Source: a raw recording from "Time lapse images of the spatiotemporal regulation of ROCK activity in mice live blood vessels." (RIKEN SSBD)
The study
Subcutaneous arterioles of living mice were imaged by two-photon microscopy before and after focal laser ablation, a model of vasospasm. Mice expressed FRET biosensors for ROCK, ERK or PKA, or a calcium sensor in smooth muscle; some were given fasudil, hexamethonium, atropine or PBS.

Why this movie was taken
It is one of several control-group ROCK recordings, for comparison with drug-treated mice. One optical plane, no projection; field 145 x 36 µm, 0.284 µm per pixel. Top: total sensor fluorescence (grey, structure only). Bottom: FRET/CFP ratio relative to its baseline median, blue 0.8 through green 1.05 to red 1.3 (higher = more ROCK activity), dim where signal is weak, grey where a detector saturated. 37 frames, about 5 s apart, 0 to 179 s. Frames 1-10 are baseline; 11-12 are black, with no images. Ablation is inferred to fall in this pause; imaging resumes at frame 13 (59 s). The saved target, presumably the ablation site, is 54% across and 87% down. The sensor is not specific to smooth muscle; the ratio is uncalibrated, unreliable in burned tissue and flowing blood, and sensitive to drift or focus, which were not corrected. Streaks in the lumen are probably moving blood cells.

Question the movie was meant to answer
Do vessel shape and the ROCK sensor ratio change after focal ablation, and if so where and when?

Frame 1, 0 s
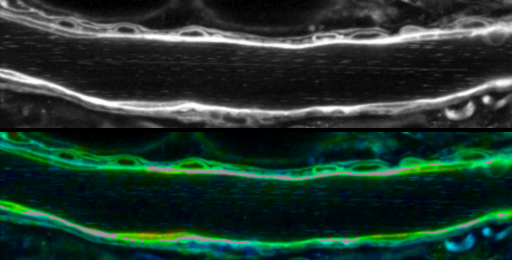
This is a living arteriole cut lengthwise, its wall built from endothelium facing the blood and smooth muscle wrapped around it. Smooth muscle sets the diameter: in arteries generally, calcium activates myosin light-chain kinase, while RhoA-driven ROCK inhibits myosin phosphatase, so contraction is sustained. The experiment will injure one spot, presumably on the lower wall just past mid-length, and ask whether the vessel constricts and whether ROCK activity rises locally or along the wall.

For now the vessel is uninjured and open, with a smooth lumen about 18 µm wide near mid-length and no focal narrowing. Short streaks along the lumen suggest that blood is flowing. The brightest, continuous lining probably includes endothelium. The oval, dark-centred profiles outside it, clearest along the upper wall, are probably cells whose nuclei exclude the sensor, perhaps smooth muscle cut across; the sensor is not cell-type specific, so this stays a guess.

The ROCK ratio sits mostly near baseline in the wall, as expected before injury. A thicker inner stretch of the lower wall, upstream or downstream of the target, reads higher. It may be a more active cell, but it borders saturated pixels, where no ratio can be read, so I would treat it as a local baseline difference.

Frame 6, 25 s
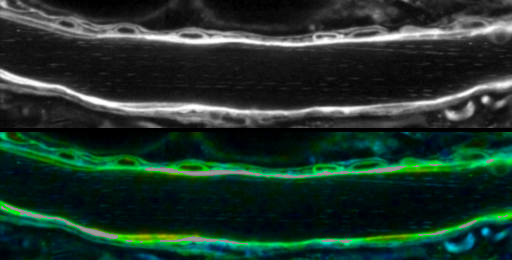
The uninjured arteriole holds its tone through these 25 s: the lumen near mid-length keeps essentially its starting width and no segment constricts. The streaks in the blood form a new pattern in each frame, as expected if cells keep flowing through between scans.

The wall does shift slightly. Its inner contour flexes by about a micron or less from frame to frame, and a shallow bend in the lower wall near one end of the field flattens and returns. Pulse pressure or breathing, sampled at different phases, could do this, so movements this small after injury should not be read as contraction.

ROCK activity shows no directional rise. The high-ratio stretch of the lower wall persists in every frame, which supports a standing local difference, whether cellular or optical, over a brief burst. Short patches along the upper wall flicker beside saturated pixels and do not spread. A convincing response to ablation would have to exceed this variation and last.

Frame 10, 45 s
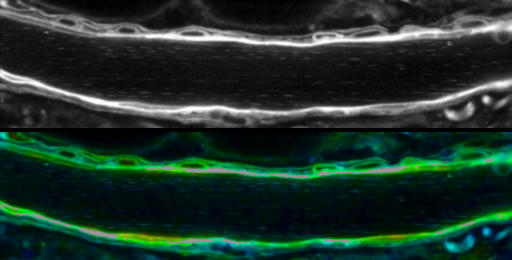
The uninjured arteriole stays in a steady state to the last baseline frame. Its smooth muscle neither constricts nor relaxes measurably: the lumen near mid-length is still about 18 µm wide, the oval cells along the upper wall keep their shapes and neighbours, and the changing streaks suggest blood is still flowing. The shallow bend in the lower wall has flattened again by 35 s and stays flatter, a passive flexing or slight focus shift rather than contraction, since the lumen does not narrow with it.

ROCK activity also shows no sustained rise. The high-ratio stretch of the lower wall persists, and a second, weaker one lies on the other side of the target, so the earlier stretch is not unique. At the presumed target itself, the wall reads near baseline and is largely unsaturated. A local rise there should therefore be detectable, provided the tissue is not burned; neither flanking stretch should be mistaken for a response spreading from the injury.

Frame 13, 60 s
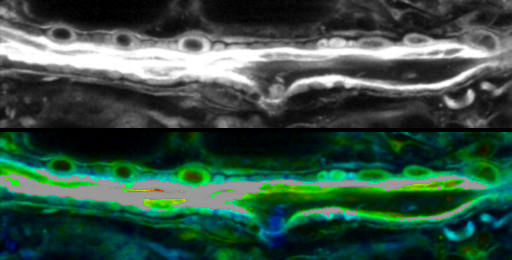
The arteriole has gone into spasm across the 15 s gap, presumably triggered by ablation. On one side of the injury the linings meet with almost no visible lumen; on the other a 6-7 µm channel persists, about a third of the baseline width. The whole lower wall moves inward there, so this is not just swelling. The cells outside the lining become round and thick, as circumferential smooth muscle cut across should when it shortens, supporting the earlier guess. Pressure loss through the wound may add to the collapse. The regular streaks have vanished, so flow has probably slowed or stopped.

At the target, the lower wall is broken and dips outward around a small clump, perhaps damaged tissue or a forming plug; its low ratio cannot be read as ROCK inactivation. The compressed, probably folded endothelium saturates the detector, hiding its ratio. Much of the readable outer wall stays near or slightly below baseline. Constriction thus precedes any clear ROCK rise here; fast calcium-driven contraction could explain that.

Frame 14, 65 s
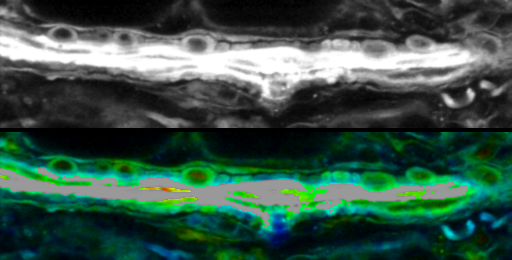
The spasm is now nearly complete along the segment. The channel left open at 60 s has all but closed: within one 5 s interval it disappears near the wound and shrinks from 6-7 µm to a slit of about 2-3 µm along its far half. Both sides contribute. The upper lining thickens inward by about 2-4 µm, while the lower lining rises only about 2 µm, dims, and keeps a dark gap above it. The tissue outside the vessel moves far less, so this is mainly closure, although a slight change of section may add to the dimming. Two upper-wall cells on that side also thicken and round, as smooth muscle cut across should when it shortens. Closure this abrupt probably combines contraction with falling pressure, letting the wall's tension overcome what little blood still held it open. Flow here has probably stopped.

At the injury, the clump remains in its outward pocket, now with a brighter rim, and the collapsed wall lies against it, which would help limit bleeding.

The rounded muscle cells keep near-baseline ROCK ratios despite shortening. Yellow-green slivers in the packed lining sit among saturated pixels and show no clear activation.

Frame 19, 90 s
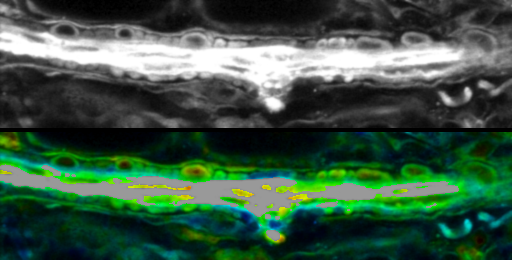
The arteriole stays in spasm, and ROCK activity now appears to rise in its wall after closure rather than before it. The linings remain pressed together with no reopening. From about 75 s the rounded, probable smooth muscle cells along the upper wall climb gradually from near or slightly below baseline to above it, on both sides of the injury, and much of the lower wall rises more weakly. This order fits fast calcium-driven contraction later sustained by ROCK restraining myosin phosphatase, though calcium is not measured here. Some cells outside the vessel also rise, so the change may not be muscle-specific. A small focus shift by 90 s alters several nuclear profiles and may exaggerate the lower wall's beading, but the ratio rise began earlier.

At the wound, a compact bright body appeared at the pocket's outer tip between 65 and 70 s and stayed: perhaps extruded cell debris or plug material. Its saturated core and rising rim are not reliable ROCK readings. The wall opposite reads lower, so the rise is not uniform.

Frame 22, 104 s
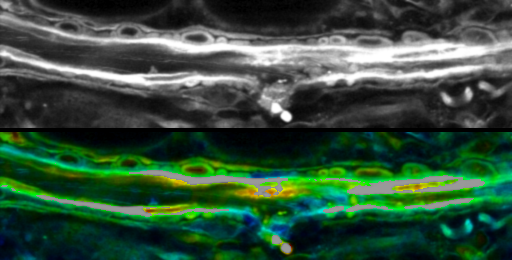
The arteriole is reopening, unevenly. On the flank that had already closed by 60 s, the packed linings begin to part by 99 s, then separate abruptly by 104 s into a channel about 6-8.5 µm wide, roughly half the baseline width or less. Faint streaks suggest blood has re-entered. The other flank, which shut last, opens only near the wound and remains a slit of about 2-3 µm beyond it; hazy material still fills much of the lumen at the wound. The outer wall moves little, so much of the new space comes from endothelium unfolding and thinning. The beaded muscle cells on the opened side also flatten, as cells stretched by returning pressure would.

Several probable muscle cells keep raised ROCK ratios, with no general fall before reopening. Pressure overcoming a still-contracted wall is therefore more likely than ROCK shutdown, although falling calcium could contribute. High ratios within the lumen are unreliable.

From 94 s, a second compact body emerges beyond the first at the wound, so material is probably still being pushed outward.

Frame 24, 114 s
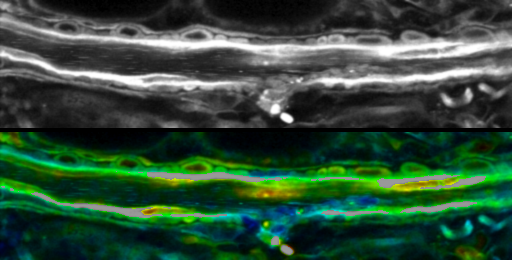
Blood now appears to move through the whole arteriole again, although the spasm is only partly relieved. At 109 s, curved streaks and a beaded track run along the first-opened flank toward the wound, as expected of cells moving along slanted paths while being scanned. By 114 s, short straight streaks like those before injury have returned, suggesting faster, more orderly flow, though its direction cannot be read. The lumen is now about 7-9 µm wide on most of the first-opened flank and beside the wound, half its baseline or less. The other flank has opened too, but only to about 4-5 µm toward its far end, where lining is still folded. Returning pressure has probably unfolded the endothelium without fully overcoming the contracted muscle. The probable muscle cells keep their raised ROCK ratios, consistent with ROCK sustaining the residual tone.

The haze beside the wound thins, leaving grainy material along the lower lining on the newly opened flank and bright specks at the wound mouth. These may be platelets or other blood cells adhering to damaged endothelium. The material's low ratio is not a reliable ROCK reading. The wound pocket stays plugged, with no visible stream escaping in this plane.

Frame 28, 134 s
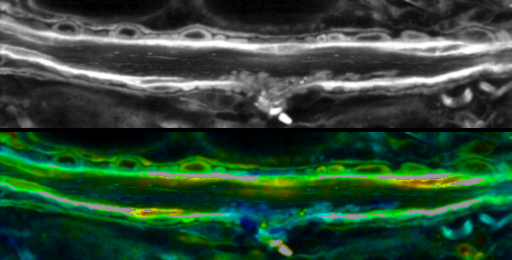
The arteriole stays open and perfused while a deposit, probably a platelet-rich plug, builds on its wounded wall. Rounded lumps a few microns or less across collect on the lower lining from 119 s, spread to the first-opened flank by 124 s, and by 134 s cap the wound mouth, protruding into the lumen by about 3 µm. Along the other flank the deposit thickens until 129 s, then looks thinner and drawn out, as if flow were shearing off loosely held cells. Their identity as platelets is inferred, and their low ratio remains unreliable.

Relief of the spasm is not smooth. At 124 s the first-opened flank narrows briefly to roughly 4 µm, both linings bulging inward, then re-expands to at least its 114 s width. The far end of the other flank, about 6 µm open at 119 s, also tightens to about 4 µm at 124 s and stays narrow. A brief pressure dip or renewed contraction could explain this. Short streaks persist, so blood probably still flows.

The probable muscle cells show no matching ROCK pulse; some read slightly lower by 134 s, too little to call decline. Residual narrowing therefore persists without further ROCK increase.

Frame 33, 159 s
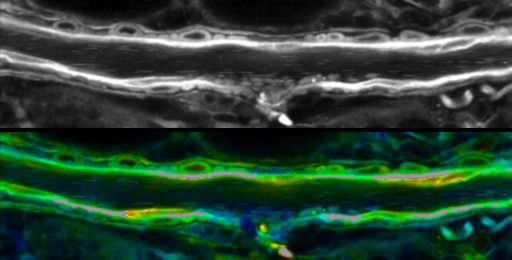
The arteriole remains perfused at about half its original width, while flow now removes more of the deposit than is added. The last tight stretch, at the far end of the later-opened flank, widens between 134 and 139 s from roughly 4 to 7-8 µm, mostly as its folded upper lining moves outward. The opposite end of the vessel widens in the same step, as a rise in pressure throughout would predict, but cells outside the wall also change outline, so a slight shift of plane may contribute. After that the calibre barely changes, so a balance has probably been reached between pressure and residual muscle tone. The lining's small undulations come and go and do not signal new constriction.

The cap at the wound mouth shrinks from 139 s and, by 159 s, is a low row of flattened lumps. Those on the later-opened flank thin too, as if shear were carrying off loosely bound cells, probably platelets. The wound stays sealed in this plane. The inner of its two compact bodies fades by 154 s, dispersing or leaving the plane.

The probable muscle cells drift slightly lower in ROCK ratio, but several still read above baseline: at most a slow decline, with tone largely persisting.

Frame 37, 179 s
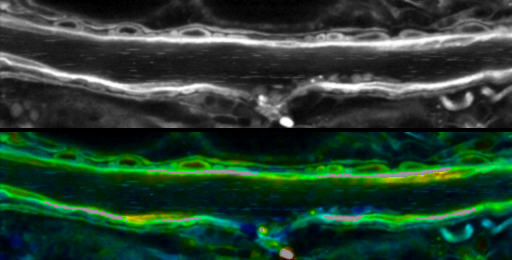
The arteriole relaxes a little further, so the balance I proposed at 159 s was not final. The flank that opened first widens from about 8-10 to 11-13 µm, with much of the change between 174 and 179 s. Its lower lining moves outward as folded layers draw together, and the upper lining straightens. Some probable muscle cells flatten, as expected if pressure is stretching a less contracted wall. The far half of the other flank also gains, from about 7-8 to 9-10 µm. The vessel remains narrower than its 18 µm baseline, and because so much of the gain falls in the last frame, it may not last. Short streaks suggest continuing flow.

The low cap largely clears from the wound mouth by 164 s, but rounded lumps, probably platelets, stand out again on the later-opened flank by 179 s. The deposit is therefore turning over, not simply washing away, while the pocket stays plugged in this plane.

Most probable muscle cells read near or modestly above baseline, with no abrupt ROCK fall accompanying the widening. Slow loss of ROCK-supported tone, falling calcium or passive stretch could each contribute. Overall, closure preceded the gradual ROCK rise, and reopening began while it remained raised.

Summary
An arteriole's calibre reflects blood pressure pushing out against smooth muscle pulling in. Known work holds that calcium starts contraction and ROCK prolongs it by restraining myosin phosphatase (PMC12650322).

Through baseline (0-45 s), this vessel stayed open at about 18 µm, with streaks suggesting flow and a steady ROCK ratio. By 60 s, after the gap, the lower wall was broken, one flank had closed and probable muscle cells had rounded. The other flank, still 6-7 µm wide, shrank to a slit by 65 s, and flow probably stopped. From about 75 s the ROCK ratio rose gradually in many of those cells, peaking some 4-10% above their own baselines. Reopening began at 99-104 s, on the flank that had closed first, while the ratio was still raised, and streaks of apparent flow returned through both flanks by 114 s. Returning pressure probably unfolded the packed endothelium against a still-contracted wall.

A deposit, probably platelets, built up at 119-134 s, then partly cleared, while the wound looked plugged in this plane. By 179 s the first-opened flank had reached 11-13 µm and most of the other 9-10 µm; ROCK ratios had drifted partway back, to about 2-7% above baseline.

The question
The movie answers partly. Shape changes clearly: compare 45 s with 60-65 s for closure on both sides of the wound, 104-114 s for reopening and 179 s for incomplete recovery.

The ROCK answer is weaker. Probable muscle cells on both flanks read near baseline at 60-65 s, higher at 75-90 s and modestly raised by 179 s. That suggests a delayed rise along the wall rather than a focus at the wound. A second control movie shows the same order: closure first, then a gradual rise along the wall. However, saturation hides the packed lining, the wound ratio is unreliable, some cells outside the vessel rise by a similar amount, cell rounding and focus shifts may alter the ratio by several percent, and the onset fell in the gap. Untreated vessels alone cannot show that ROCK maintains the spasm.

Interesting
1. The flank that closed first reopened first, and the one that shut last opened last. The first may be nearer the pressure source: blood trapped beyond the wound would hold the far side open briefly, and returning blood would reach it last. The deposit trailing along the later-opened flank would fit. The order is clear; the cause is a guess. Measure flow direction before ablation, then repeat with the target moved along the vessel.

2. The outer wall opposite the wound read low from about 75 s, lowest near 100-120 s, while muscle on both flanks was raised; it drifted back toward its starting value by 160-179 s. Two other controls also show low ratios in the wall near or opposite the wound late in the recording. Local injury could blunt ROCK there. Permanent laser bleaching of the sensor's acceptor fits the recovery poorly, unless other cells moved into the plane. My confidence is low to moderate. Test a phosphorylation-dead sensor, direct acceptor measurement and a sub-damaging laser dose.

3. The deposit grew, cleared from the wound mouth by 164 s, yet stood out again on the later-opened flank by 179 s, while the pocket stayed plugged. A stable core with a loosely held, shear-sensitive shell would behave this way; non-occlusive arterial thrombi elsewhere grow, shrink and then stabilize (PMC13004377). The turnover is fairly clear, though focus could contribute; platelet identity is only probable. Label platelets and fibrin, image in three dimensions, and block platelet adhesion.

